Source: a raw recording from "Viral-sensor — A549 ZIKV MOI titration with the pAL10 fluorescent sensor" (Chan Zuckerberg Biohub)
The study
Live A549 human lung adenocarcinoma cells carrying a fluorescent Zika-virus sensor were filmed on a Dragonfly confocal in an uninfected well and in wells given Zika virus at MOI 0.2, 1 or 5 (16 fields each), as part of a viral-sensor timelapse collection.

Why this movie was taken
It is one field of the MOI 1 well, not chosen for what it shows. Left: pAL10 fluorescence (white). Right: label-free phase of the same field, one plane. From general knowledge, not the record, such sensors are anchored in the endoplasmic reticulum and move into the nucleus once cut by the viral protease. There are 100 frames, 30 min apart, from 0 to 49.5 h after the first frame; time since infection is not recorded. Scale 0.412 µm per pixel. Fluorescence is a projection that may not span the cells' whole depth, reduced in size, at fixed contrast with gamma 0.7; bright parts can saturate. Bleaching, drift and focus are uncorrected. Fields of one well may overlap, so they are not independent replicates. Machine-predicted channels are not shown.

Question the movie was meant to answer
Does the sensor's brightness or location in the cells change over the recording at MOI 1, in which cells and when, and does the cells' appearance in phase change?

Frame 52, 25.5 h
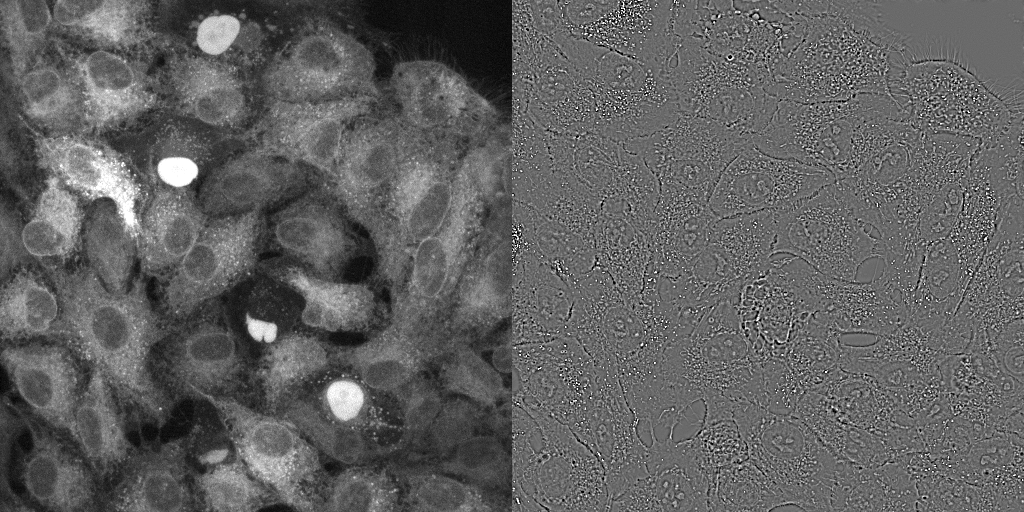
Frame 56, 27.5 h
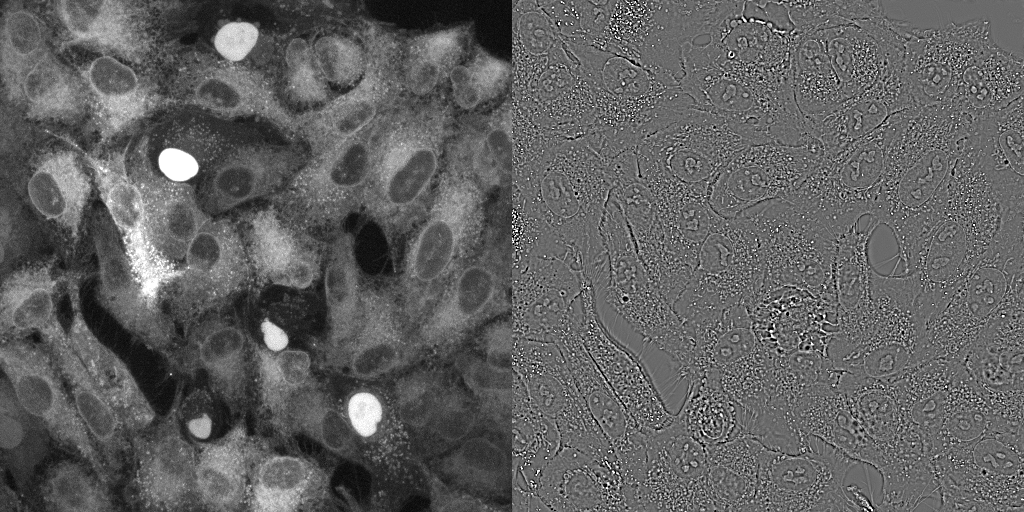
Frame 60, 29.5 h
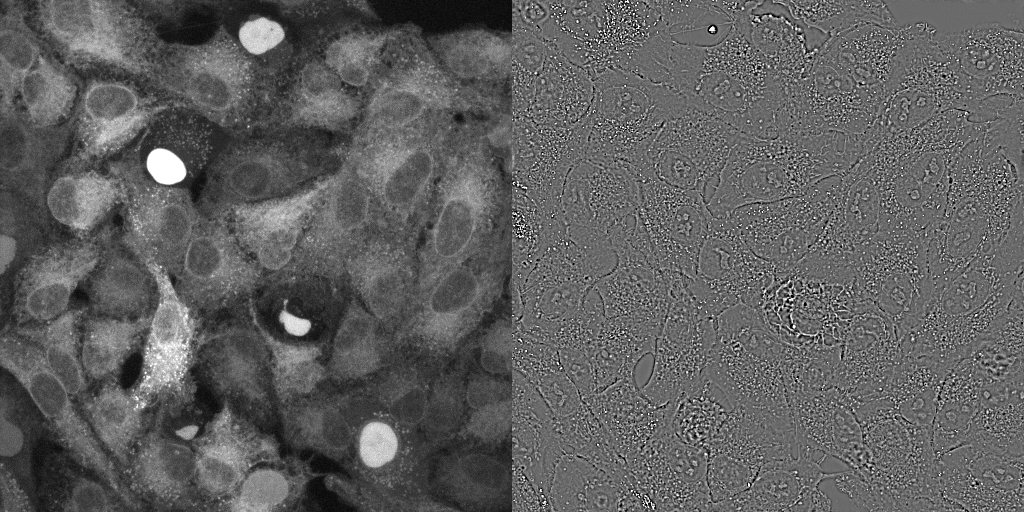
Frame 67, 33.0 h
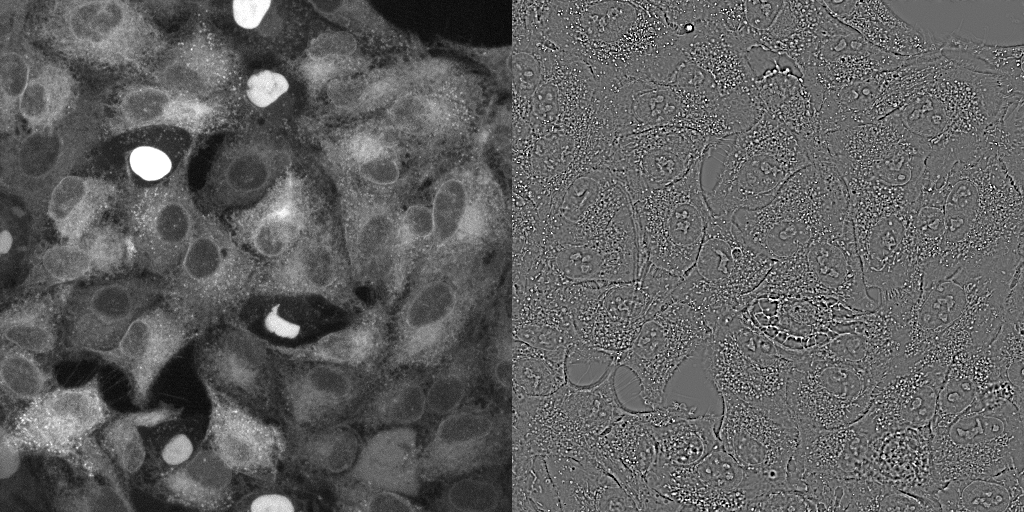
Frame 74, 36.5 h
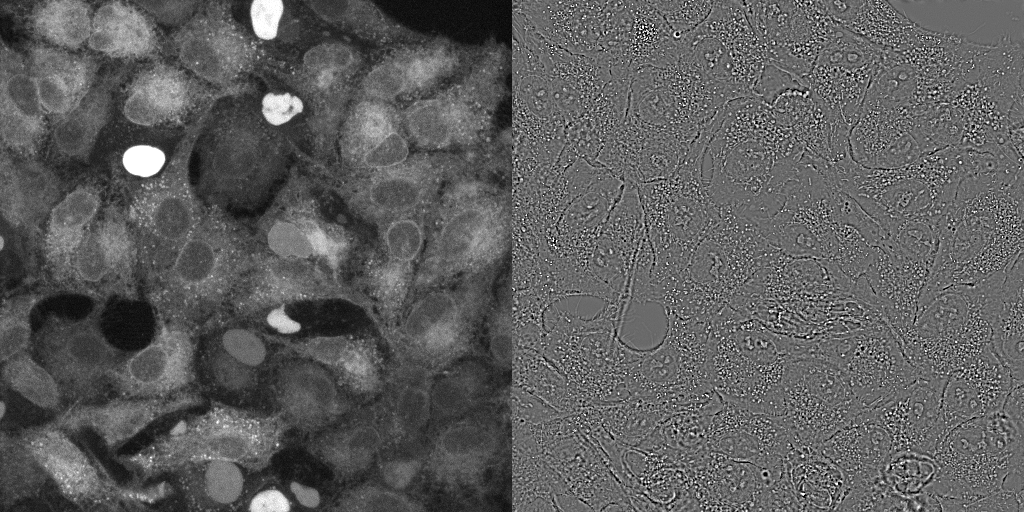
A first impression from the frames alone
Nuclear sensor leaks out, returns, then is lost for good. Seen (measured in my notes): at 30 h nuclear signal falls to about half while cytoplasmic signal rises by about 60%. By 31.5 h most is nuclear again. From 32.5 h it fills the whole body, which rounds and becomes a remnant by 36.5 h without daughters. Inference: a nuclear envelope rupture that reseals, followed by a failure that does not. Once cut, the sensor may double as a nuclear integrity reporter. A temporary import block is the main alternative, since flavivirus proteases can affect nuclear transport factors.

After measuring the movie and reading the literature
Nuclear sensor leaks and returns before delayed mitosis
In one Zika-exposed cell a fluorescent marker partly escaped from the nucleus, was pulled back over about an hour and a half, and then spread through the whole cell as it rounded up and probably divided, with the products breaking up about an hour and a half after the marker had gathered again.

What caused the leak could not be tested: there is no chromatin, lamin or second import marker, sampling is 30 min, and this is one cell.

The bright nucleus to the lower right of the first responder does leak and refill. Between 29.5 and 30 h its signal fell by about a third while the surrounding cytoplasm rose by half. That step was mostly redistribution: a disc covering nucleus and surroundings lost only 1.4%, and neighbouring nuclei stayed steady. The outline stayed sharp while the cell body lit up. By 31.5 h the nucleus was back to its 29.5 h level, but only 80% of its 29 h level; the drop from 29 to 29.5 h had no matching cytoplasmic gain, so part of the dip is something else.

The ending differs from the first reader's account. At 32.5 h sensor filled the cell and no nucleus could be seen. The cell rounded for about four hours with the bright rim of a mitotic cell, a dividing line appeared low in it, and it respread. From 37.5 h sensor gathered into one compact body, then a second about 10 µm away at the image edge; at 39 h they fragmented. The likeliest reading is a slow mitosis whose products died. Slippage, or a neighbour's nucleus, is not excluded. Death of progeny after division is known for Zika-infected neural progenitors, but it was not seen in the three other divisions here that were followed.

I found five sensor-positive cells that lost nuclear signal completely and rounded or divided, counting this one. A partial leak with sharp outline came first in three, and in two of the four others, one at MOI 5 and one at MOI 1. The remaining two lost signal in one step, with no partial stage captured. Refilling before breakdown happened in one of five, this cell. Leakage of an NLS reporter through an apparently intact lamina in early prophase is published, though it lasts minutes. A stalled or reversed mitotic entry is therefore plausible, but no better established than chance rupture and repair. An import block is less likely, given abrupt loss and spontaneous recovery.

No second leak-and-refill met the census rule in five other movies, but it undercounts and three near-threshold steps were not viewed. The uninfected field has no nuclear sensor, so any link to infection is untestable here. The practical lesson, limited to these five cells: nuclear sensor can be lost because a cell enters mitosis, so follow the cell before scoring envelope rupture or lost protease activity.

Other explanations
1. Interphase envelope rupture and repair in a cell that later divides (about 40%, not separable from the favoured reading). For: fast loss, refill over 1.5 h, sharp outline; cancer-cell ruptures are well known; notches in the nucleus at f56-57 and f65. Against: no burst point seen; closeness to division would be chance.
2. Temporary import block, for example by viral cleavage of nucleoporins (about 10-15%). For: Zika infection altered TPR, Nup153 and Nup98. Against: abrupt loss and spontaneous recovery; not tested with another cargo.
3. Second loss is terminal envelope failure or dying, not mitosis (about 20%). For: the products break up; lower body is cut by the edge; 3 mitoses followed long enough elsewhere did not end in death, so this outcome is atypical. Against: 4 h of mitotic-looking rounding, dividing line, re-import into two bodies; 3 of 4 other sensor-positive cells with full mixing visibly divided and the fourth re-imported after rounding.
4. Focus, cell height or bleaching for the whole first leak (about 5%): cannot make a whole cell body brighten at f61, but may account for the f59-60 drop and the slow disc decline.

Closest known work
NEAREST, PMC8823707 (opened in passages): 3xGFP-NLS leaks from DT40 nuclei in early prophase with an apparently intact lamina, before breakdown. Same partial leak; differs in chicken cells, synchronised entry, minutes-long, and no refill in the passages read. What is left as new is only the refill over 1.5 h before breakdown, in one infected cell.
PMC5180086 (opened in passages): Zika infection of human neural progenitors gives abnormal mitoses and death of progeny after division. Same outcome; differs in cell type, no leak in passages read.
PMC9640912 (opened in passages): ER-anchored, protease-released GFP-NLS reporter for dengue in U2OS. Same sensor principle; passages read report nuclear entry, not leak or division.
PMC7354628 (opened in passages): Zika and dengue protease alters nucleoporins; basis of the import-block rival; no live transport in passages read.
Abstract or opening only: PMC8657813 and PMC13761373 (interphase rupture and repair), PMC11962124 (PLK1 inhibition holds cells in a prophase-like state for hours), PMC5007458 (antephase), PMC5850402 (Zika live-cell system).

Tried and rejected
Focus, bleaching and height as the sole cause of the first leak: rejected for f60-61 by disc sums, neighbours and the lit cell body, not for f59-60. Leak census: found the known event plus two, both pre-division on viewing. It needs bright, compact, well-tracked nuclei and a drop below 0.8 with ring above 1.1, so it undercounts. Steps just outside the rule were NOT viewed as possible leaks: other9 #14 f70 (nucleus x0.56, ring x1.07), other5 #12 f37 (x0.82, ring x1.20), other5 #8 f60 (x0.84, ring x1.15); a daughter nucleus in a check also dims between f68 and f70. So '0 of 5' is not a proof of absence. Main-cell tracking before f47 jumped between cells; only the f43 area is quoted from it, as a caution. Of 33 long tracks ending early away from the edge, 28 were viewed and 5 were not; among those viewed were two more one-step losses (MOI 5 f84, divided; MOI 1 003003 f58, rounded then re-imported). No MOI 0.2 movie was offered. Overlap of MOI 1 fields was not tested. 
RAW DATA: the fluorescence is a projection that may miss depth, with gamma and saturation. It could produce the dimming at f68-74, the rough match of sums and some of the slow decline; it could also hide a small hole or a second body. It is unlikely to produce the sharp whole-cell brightening at f61.

